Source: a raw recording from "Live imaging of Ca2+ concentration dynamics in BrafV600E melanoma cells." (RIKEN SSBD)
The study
The authors ask what triggers Ca2+ transients in mouse tumour cells, used as a proxy for prostaglandin E2 secretion. The collection also holds intravital two-photon and whole-mouse bioluminescence movies.

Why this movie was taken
It is one of a set of 3-minute recordings of parental or Tbxa2r-knockout melanoma cells, taken in sequence in six dishes as medium and then thromboxane receptor agonists were added. Here, cultured, serum-starved knockout cells (no thromboxane A2 receptor) express GCaMP6s and receive 100 nM I-BOP, a receptor agonist. The addition time is not recorded (inferred: around the start). Inferred earlier steps in this dish: medium about 8 min before, 10 nM I-BOP about 4 min before; no recorded washout. Wide-field, 40x, 0.568 µm per pixel; 19 frames about 10 s apart (4 s exposure), 0 to 180 s. Left: GCaMP6s in grey (brighter when cytosolic Ca2+ rises), fixed contrast, gamma 0.7. Right: dF/F of the same field, black (0) through red and yellow to white (1 or more). F is each pixel's 20th percentile over the movie, background included; field-wide changes were subtracted. Movement and focus shifts also appear in dF/F; a rise lasting the whole movie does not. Binned 5 x 5, hot pixels rejected, lightly smoothed.

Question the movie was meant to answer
Does cytosolic Ca2+ change in cells lacking the thromboxane A2 receptor during exposure to 100 nM I-BOP, and if so, where and when?

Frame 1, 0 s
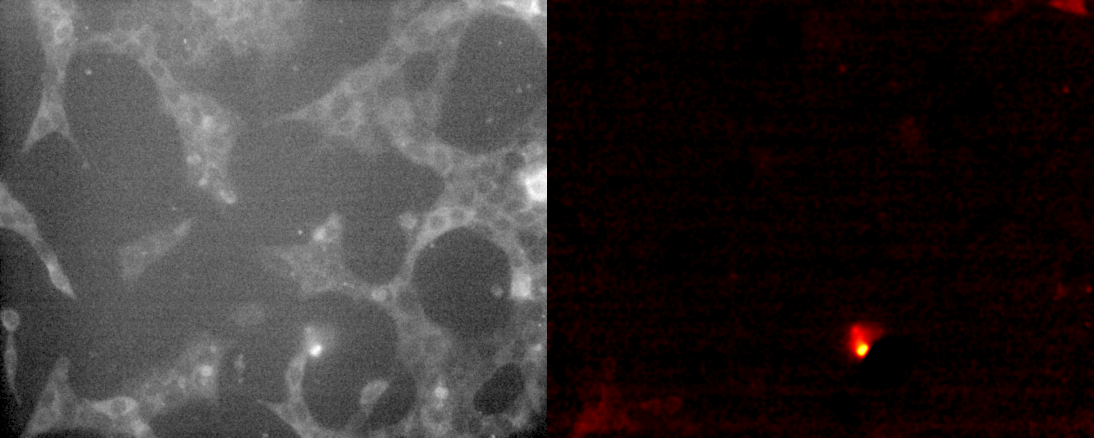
These BrafV600E-type melanoma cells are linked into cords and patches around cell-free gaps, and most are quiet at this moment. GCaMP6s fills their cytoplasm dimly, with darker, probably nuclear areas in many cells, and dF/F is near zero across most of the network.

In cells with the thromboxane receptor, agonist binding typically activates Gq and phospholipase C; IP3 then releases Ca2+ from the ER. That Ca2+ can activate cytosolic phospholipase A2, freeing arachidonic acid for prostaglandin E2 synthesis, hence the proxy. I-BOP activates the receptor at low nanomolar doses (EC50 about 1.8 nM, PMC13039517), so 100 nM should saturate it. These cells lack it, so any remaining transients would have to be spontaneous, or come from another receptor or from handling.

The clearest Ca2+ candidate is the cell in the upper right corner, which is raised over the part of its body in view, with dF/F up to 0.2, while the tissue beside it stays near baseline. The cells at the lower left are raised more weakly and diffusely, which could be Ca2+ or an uneven background.

An object beside a round gap is brighter, with a small intense spot and a weaker halo. The below-baseline patch next to it suggests bright material that later moves there, so movement is a serious alternative to Ca2+. The brightest cells at the right margin barely register in dF/F; they may be thick, strongly expressing or steadily Ca2+-loaded.

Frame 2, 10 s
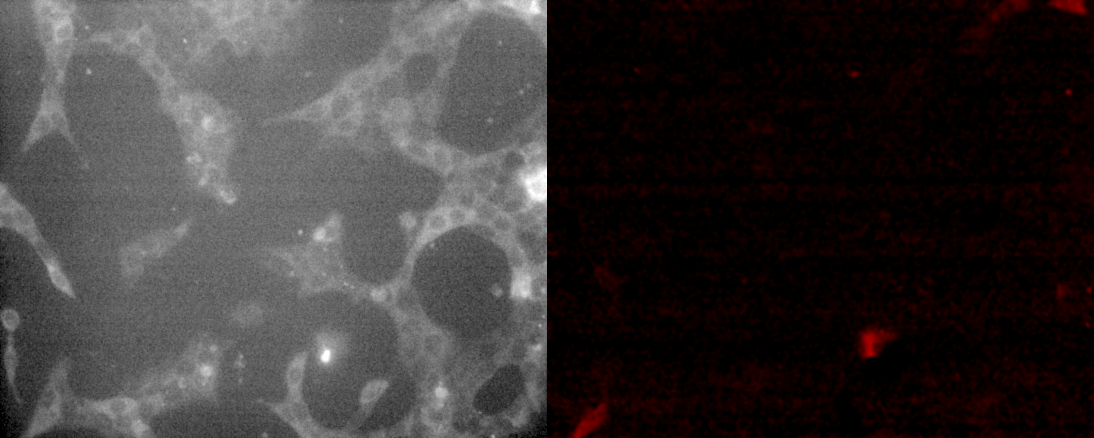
The knockout network stays quiet, with no coordinated Ca2+ rise across the cords. That fits loss of the receptor that would couple I-BOP to Gq and IP3, although the uncertain addition time means this interval alone cannot settle it.

The bright object by the round gap has shifted about 7 µm from the rim and farther into the gap, carrying its halo, while GCaMP6s stays intense in its core. Its lower dF/F therefore need not mean that Ca2+ was cleared. This strengthens the movement explanation: it is probably a loosely attached, rounded or dying cell, or a fragment of one, drifting or being pulled along.

The upper right corner cell is a better Ca2+ candidate: it stays almost as high as at 0 s without moving, and its neighbour along the top edge is slightly raised as well. At the lower left edge, the earlier diffuse haze has given way to a modest rise shaped like one elongated cell. Small spontaneous transients are the likeliest reading, though a slight change of shape or focus is possible at the lower left. Only these few cells join in, so nothing is visibly spreading through the network.

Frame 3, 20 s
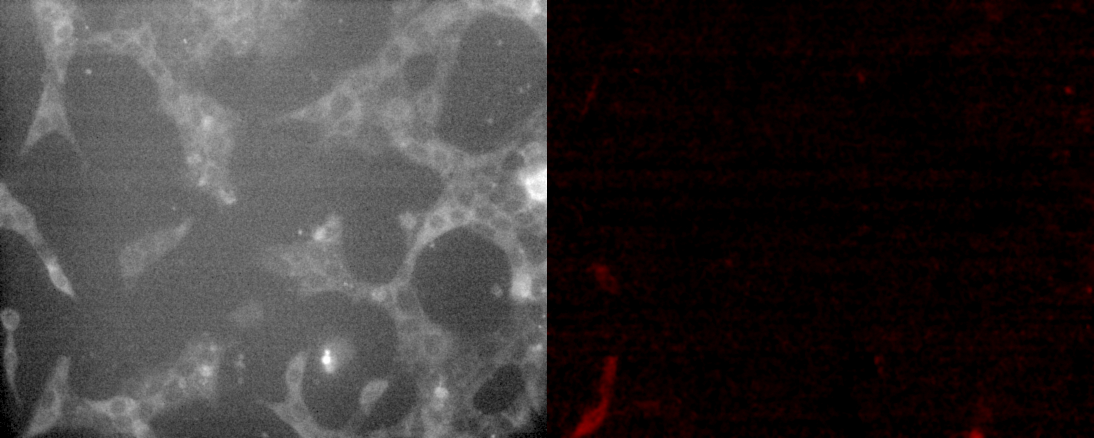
A few individual knockout cells show small, separate rises while the network as a whole stays quiet. In the elongated cell at the lower left edge, the raised signal now runs from its body along its upward extension. That whole-cell pattern makes a modest cytosolic Ca2+ rise more likely, perhaps from store release or entry across the membrane, though spreading or a focus change could still contribute.

The small spindle cell at the free end of the left-hand cord has also risen very slightly, and a cell at the bottom edge brightens to a level like that of the lower-left cell. These sites are far apart and the cells between them stay near baseline, which looks more like independent activity than a shared agonist response or a wave. The raised signal in the upper right corner cell has mostly gone, so its Ca2+ has probably been cleared.

The object in the round gap has returned nearly to baseline in dF/F, yet its GCaMP6s core stays intense and now looks double-lobed. Its earlier signal therefore probably came from movement, not a Ca2+ transient.

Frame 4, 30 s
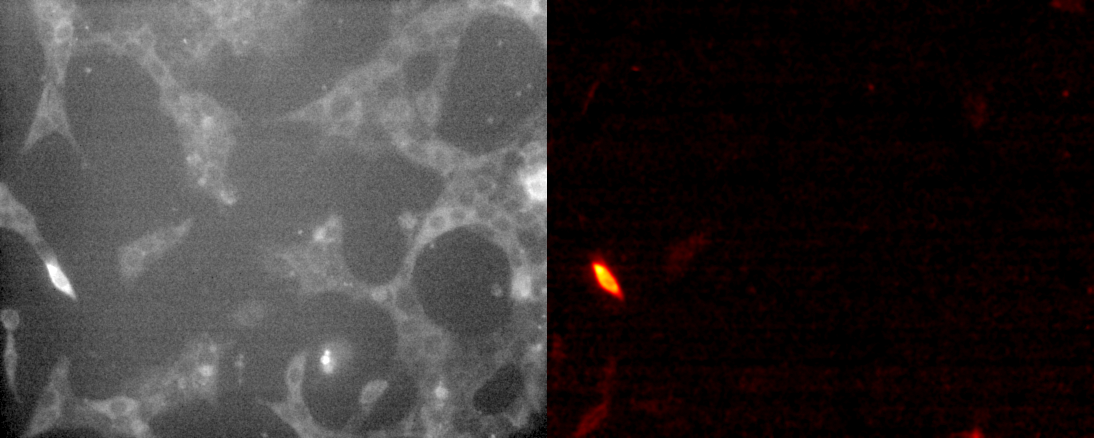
A single knockout cell fires a strong cytosolic Ca2+ transient: the small spindle at the free end of the left-hand cord goes from a slight rise, dF/F about 0.06, to about 0.6 within 10 s. GCaMP6s brightens through its whole body, leaving the nucleus a little darker, while its outline stays in place, so movement cannot easily explain it. The faint signal at 20 s was probably the start of this rise.

The rise stops sharply where this cell meets the cord, so Ca2+ or a messenger such as IP3 is not visibly passing to its neighbour. Store release, perhaps amplified by IP3 receptors, or a burst of Ca2+ entry could produce it. Without the thromboxane receptor, it is probably spontaneous or driven by another input.

The lower-left cell is fading, consistent with a small transient being cleared, while the cell at the bottom edge rises a little further on its own schedule. The isolated island to the spindle's right is barely raised, and the network remains quiet.

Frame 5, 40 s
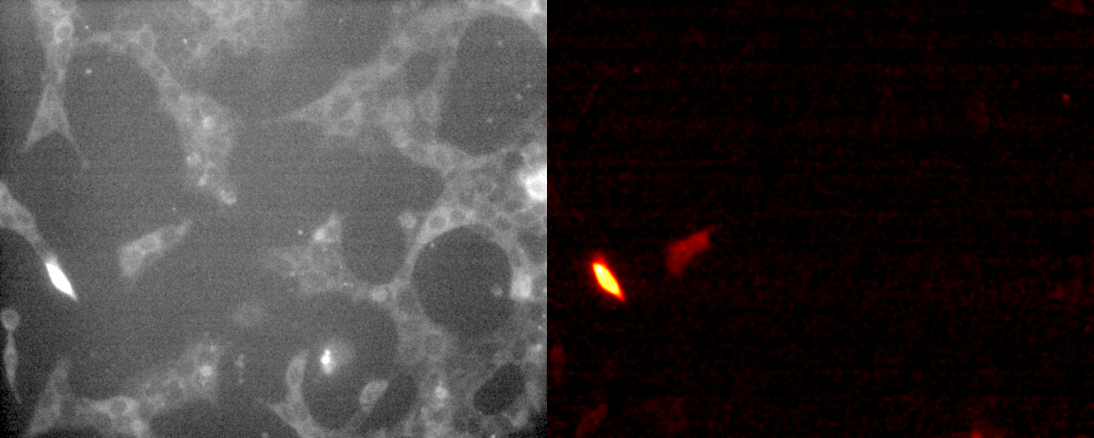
A neighbouring pair of knockout cells now joins with its own Ca2+ rise: the isolated island to the spindle's right goes from barely raised to a modest rise filling its whole outline. Two nuclei stand out as GCaMP6s brightens around them, so at least two adjoining cells respond in the same 10 s. Their shape does not obviously change, so cytosolic Ca2+ is the likeliest cause.

The spindle is still climbing, from about 0.6 to 0.8 in dF/F, more slowly than in the previous interval; with the background removed, it is at least three times as bright as at rest. Ca2+ release or entry is therefore probably still outpacing removal by SERCA and plasma-membrane pumps; GCaMP6s unbinding is too fast to explain 10 s of persistence.

The spindle and island are separated by a cell-free gap, so direct junctional spread is unlikely. A diffusing signal such as ATP is possible, but the cord cells touching the spindle stay quiet, and coincidence is equally plausible. The bottom-edge cell stays raised and the lower-left cell continues to fade, each on its own schedule. Most of the network remains near baseline, still arguing against a shared I-BOP response.

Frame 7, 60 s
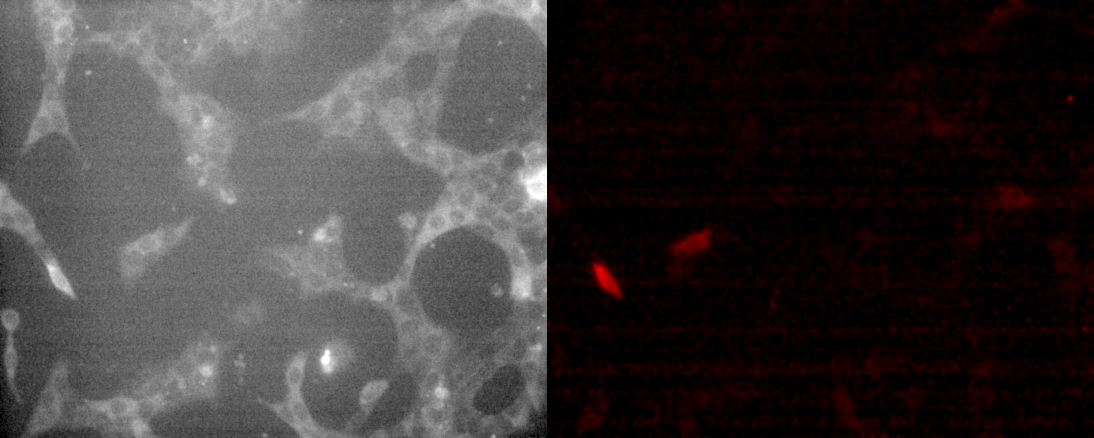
The spindle cell ends the main phase of its Ca2+ transient: after holding its peak at 50 s, it loses about 70% of its dF/F within the next 10 s, with its outline unchanged. Release or entry has probably weakened, letting SERCA and plasma-membrane pumps take over. GCaMP6s unbinds fast enough that it may lag but cannot account for the long high phase. Ca2+ remains above baseline.

The island's two cells now part ways. The lower-left cell loses more than half its signal by 50 s and nears baseline by 60 s, while the upper-right cell brightens further at 50 s, then begins to fade. Each surrounds its own nucleus, so adjoining cells are running differently timed transients with little sign of sharing Ca2+.

The bottom-edge cell drops to near baseline by 50 s, ending a rise of about 30 s. A faint patch strengthens at 60 s in the right-hand cord above the large right-hand gap, and the elongated cell at the bottom, beside the gap holding the bright object, also rises slightly; either could be a small Ca2+ rise or a focus change. The cord cells touching the spindle still do not follow, so the activity remains sparse and local rather than a shared I-BOP response.

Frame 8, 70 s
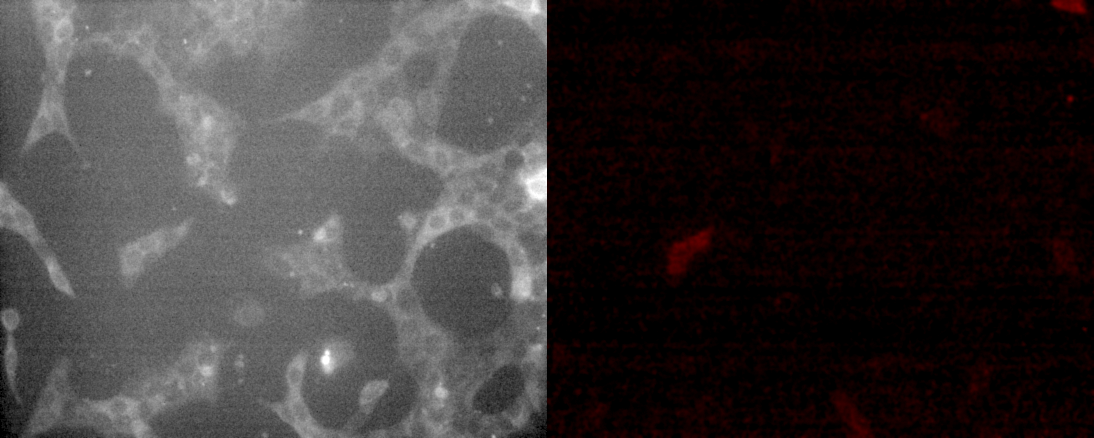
The spindle cell completes its Ca2+ transient, falling from about a quarter of the dF/F scale to baseline in 10 s while its outline stays in place. SERCA and plasma-membrane pumps have probably overtaken a source that has now shut off; a sustained influx would have left a plateau.

In the island, the lower-left cell, which had dropped almost to baseline, rises again as the upper-right cell dims slightly. This second rise within about 30 s supports separate timing and suggests oscillation, perhaps from store release and refilling, though a signal passing from the upper-right cell is possible.

The upper right corner cell, raised in the first 10 s and quiet by 50 s, brightens again over the same outline. The repeat makes Ca2+ much likelier than movement at the edge. The elongated cell at the bottom holds the modest rise it reached at 60 s. The patch above the large right-hand gap has faded, so it was brief at most. These scattered sites still do not resemble a shared I-BOP response.

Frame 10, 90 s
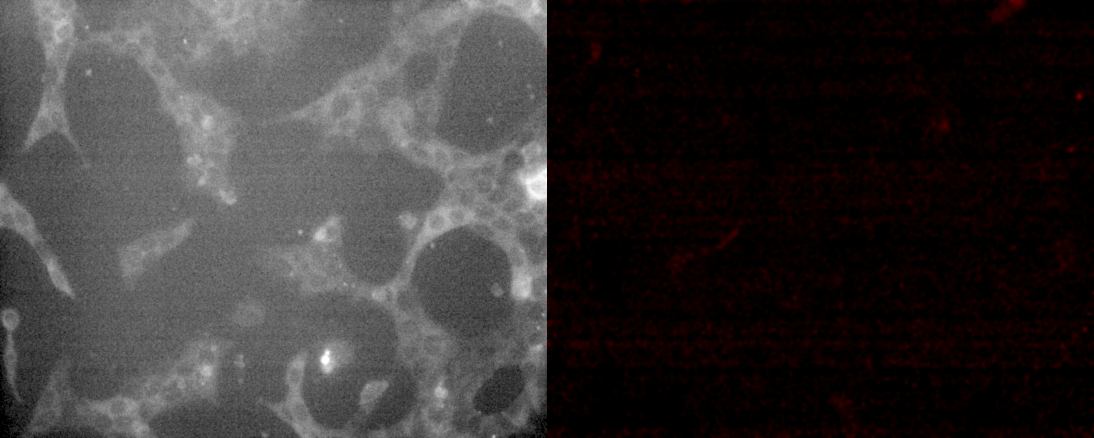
The island ends its second Ca2+ rise, dimming slightly by 80 s and falling almost to baseline by 90 s. Removal by pumps has probably overtaken release or entry, and at the next 10 s samples no third rise has followed, so oscillation remains only a possibility. A thin streak lingers along its upper extension; being narrow and edge-like, it may be a slight shift of that process instead of retained Ca2+.

At the upper right, the corner cell holds its second rise through 80 s and drops to baseline by 90 s. A separate cell just along the top edge rises clearly at 80 s and is weaker but still raised at 90 s. It had been slightly raised at 0 to 20 s and again at 60 s, before the corner cell fired at 70 s, so its activity does not simply follow a signal from the corner; independent timing is more plausible.

A branched cell at the right side of the central cord brightens modestly at 80 s and is back to baseline by 90 s, without recruiting neighbours. The bottom elongated cell fades too. This knockout network still shows scattered, short transients, not a shared I-BOP response.

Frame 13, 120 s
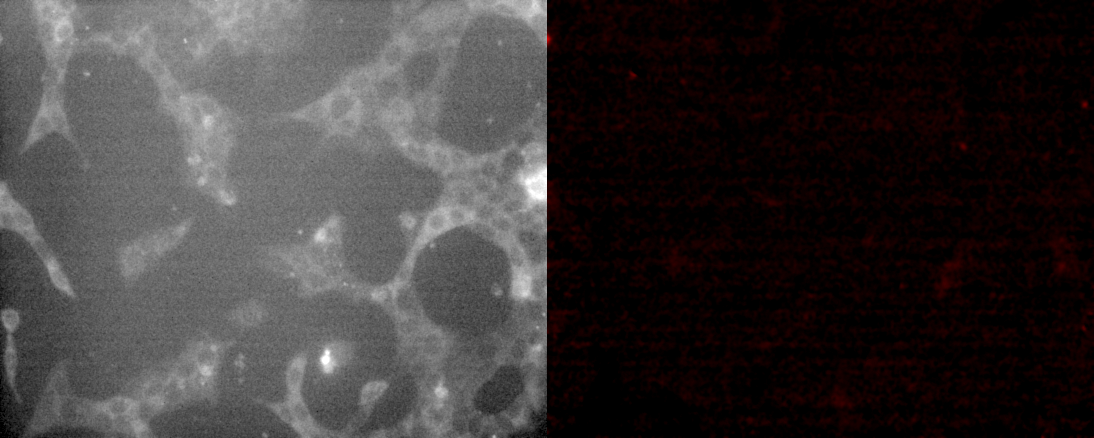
The elongated cell at the bottom, beside the gap holding the bright object, has a second brief Ca2+ rise. Its signal had nearly faded by 90 s, becomes clearly raised along its body at 100 s, holds at 110 s and is almost back to baseline by 120 s. Recurrence within the same outline, about 30 to 40 s after its earlier rise, makes cytosolic Ca2+ more likely than edge movement, though one repeat does not establish oscillation. A store that releases, is pumped full again by SERCA and releases once more could produce it; intermittent entry is an alternative.

The upper-right edge cell dims by 100 s and is at baseline by 110 s, without recruiting neighbours. The island shows only a weak haze at 100 to 110 s, far below its earlier rises. A cord cell on the left rim of the large round gap is faintly raised at 110 to 120 s, too little to separate from a focus change.

By 120 s the knockout network is almost silent, with no delayed shared response to I-BOP so far.

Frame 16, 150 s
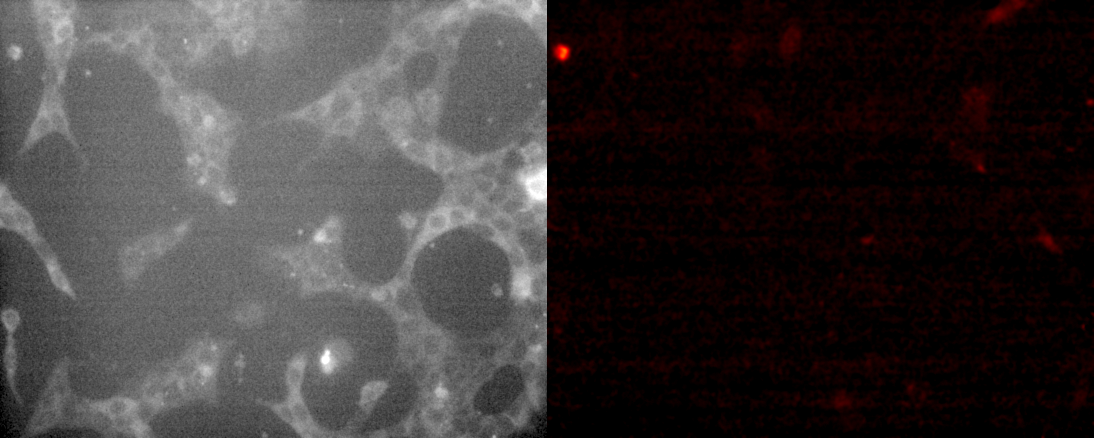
The knockout network stays almost silent through 140 s, apart from a brief weak rise at 130 s in the cell along the top edge of the upper-right gap. At 150 s several far-apart cells brighten weakly together. That top-edge cell, the one raised at 80 to 100 s, rises again over the same outline. A rounded cell on the left rim of the same gap brightens over its whole body, and weaker signals appear in the top-centre patch and on the upper-right rim of the large right-hand gap.

Small, independent Ca2+ rises explain the two whole-cell signals best, and the top-edge cell has now switched on and off more than once. The rim signal is narrow, so a slight focus or shape change remains possible there. A late, weak agonist effect through another receptor is possible, but most cells do not join.

The strongest signal is not a Ca2+ transient: a round GCaMP6s-positive body, about 8 µm across, reaches the left edge at 120 s and drifts in, crossing a cell-free space beside the upper-left cord. It is probably a detached cell or fragment carried by the medium.

The spindle and island stay at baseline, with no repeat of their transients. The faint signal on the large gap's left rim has almost gone by 140 s.

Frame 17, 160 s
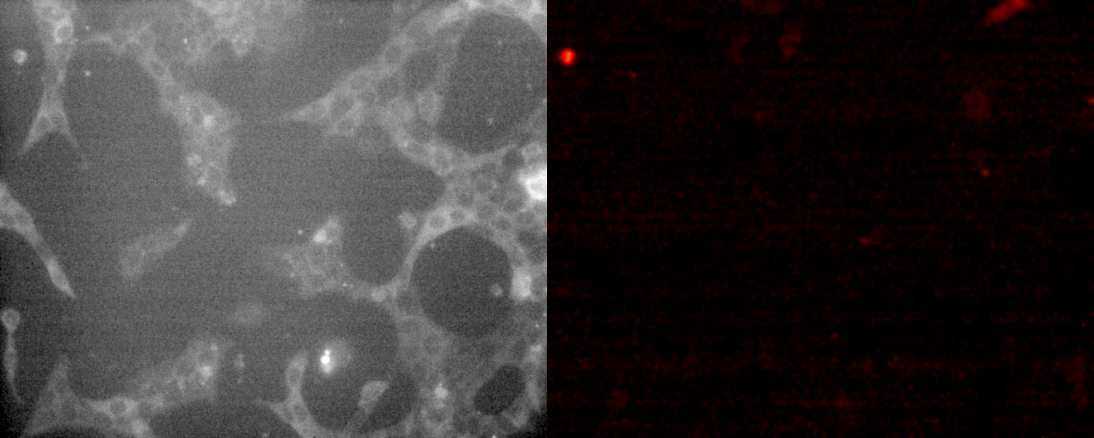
The weak rises that appeared together at 150 s now go separate ways, which argues against one shared agonist response or a single uniform focus shift. The cell along the top edge of the upper-right gap brightens further over the elongated outline it showed at 80 to 100 s. A recurring cytosolic Ca2+ rise is therefore the best reading, with release or entry still slightly exceeding removal; spreading would not readily switch on and off in the same shape. The rounded cell on that gap's left rim holds most of its signal, the top-centre patch weakens, and the signal on the large right-hand gap's upper-right rim is almost gone.

The detached round body drifts farther inward by about 4 µm, half its own width, and stays bright in dF/F because it occupies formerly empty medium, so its signal still says nothing about Ca2+.

The spindle and island remain at baseline. At 160 s the knockout network still shows no broad response to I-BOP.

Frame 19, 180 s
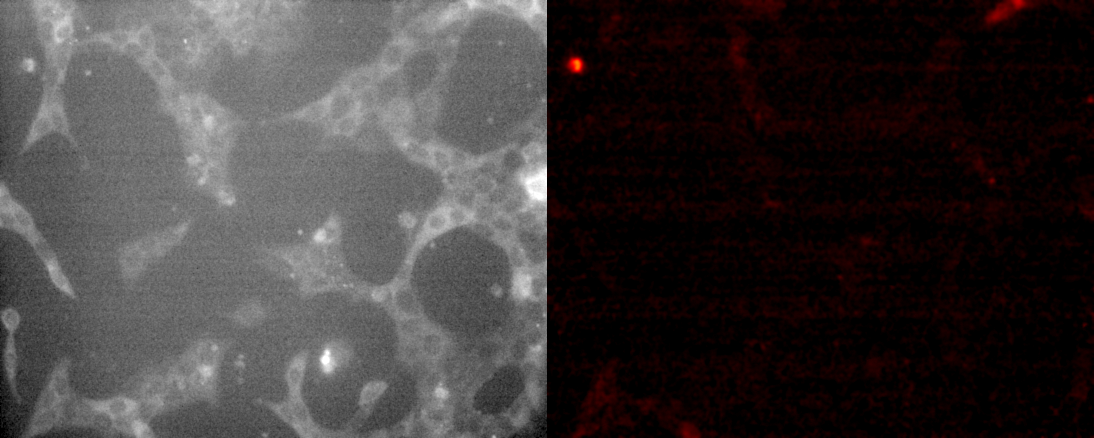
The knockout network ends the recording without a shared Ca2+ response to I-BOP. The cell along the top edge of the upper-right gap stays raised through 180 s, the longest of its rises in this movie. It had returned to baseline between earlier ones, over the same outline, so renewed Ca2+ entry or release that pumping has not yet cleared is likelier than spreading. Its end is not recorded. The rounded cell on that gap's left rim is back to baseline by 170 s.

A faint, broad rise at 180 s covers the triangular patch at the lower left, including the elongated cell active in the first 40 s and its neighbours; it could be weak Ca2+ or uneven background. A small spot at the bottom edge strengthens from 170 s, and a late Ca2+ rise is possible there. A narrow streak along the gap-facing edge of the upper central cord looks more like slight cell or focus movement.

Scattered transients therefore do not require the thromboxane receptor. This recording alone cannot show whether I-BOP alters how often they occur, and a steady rise throughout would be missed.

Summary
GCaMP6s reports cytosolic Ca2+ in melanoma cells that lack the thromboxane receptor, the usual route by which I-BOP would drive Gq, IP3 and store release. The network stayed mostly quiet, with scattered, local rises. The upper right corner cell was raised at 0 to 10 s and again at 70 to 80 s. A cell at the lower left edge faded after 30 s, and one at the bottom edge rose from 20 to 40 s. The spindle cell at the free end of the left cord fired strongly at 30 s, peaked at 40 to 50 s and was back at baseline by 70 s, probably as pumps outpaced a failing source. The neighbouring island, at least two cells, rose at 40 s; its upper-right cell peaked at 50 s and its lower-left cell rose again at 70 s, clearing by 90 s. The elongated bottom cell rose modestly at 60 to 80 s and more at 100 to 110 s. The network was nearly silent from 120 to 140 s. A top-edge cell near the corner rose repeatedly, most clearly at 80 to 100 s and from 150 s to the end. The bright signals at 0 s in the lower round gap and from 120 s at the left edge were probably moving cells or fragments, not Ca2+.

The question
Partly answered. Cytosolic Ca2+ does change in a few knockout cells: strongly in the spindle (30 to 60 s), clearly in the island (40 to 80 s) and the upper right corner cell (0 to 10 and 70 to 80 s), and modestly in the bottom-edge, bottom elongated and top-edge cells. No frame shows a network-wide rise; at most about 5% of the cell area was raised at once. In the parental medium-only recording, by contrast, about half the cell area was raised in the first frame and settled within about 30 s, so a shared change of that kind would have been visible here; its cause is not known. Another knockout dish given only medium also had isolated whole-cell transients, for example at 40 and 150 s. Such transients therefore need neither the receptor nor I-BOP. Whether I-BOP changes their frequency remains open: its addition time is unrecorded, earlier doses may have desensitised other receptors, dishes differ in density and focus, and in two other knockout dishes at 100 nM the raised area drifted up to about 10%. A rise lasting throughout would be invisible in dF/F.

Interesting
1. The clearest transients occurred in cells bordering gaps: the cord-end spindle, the island, the elongated bottom cell and the cells along the top of the upper-right gap. Thick cord interiors looked quiet. Extensive cell contact might suppress Ca2+ activity. Confidence is low: there are few events, and overlapping cells could dilute dF/F. Compare transient rates across plating densities by confocal imaging.

2. The spindle's transient stopped at its junction with the cord, and the island's two adjoining cells followed different time courses. This suggests little effective gap-junction coupling, or neighbours not ready to release Ca2+. The boundaries are clear, but their cause is uncertain. Test dye transfer, and uncage IP3 in single cells with and without a gap-junction blocker.

3. Several cells rose more than once in the same outline: the island's lower-left cell and the bottom cell 30 to 40 s apart, and the corner and top-edge cells about 70 s apart for their clearest rises. Store release and refilling could explain this. Confidence is moderate for recurrence, low for regular oscillation. Record longer and faster, in medium alone and with I-BOP, then compare Ca2+-free medium, SERCA inhibition and phospholipase C inhibition. Apyrase would test for ATP signalling.

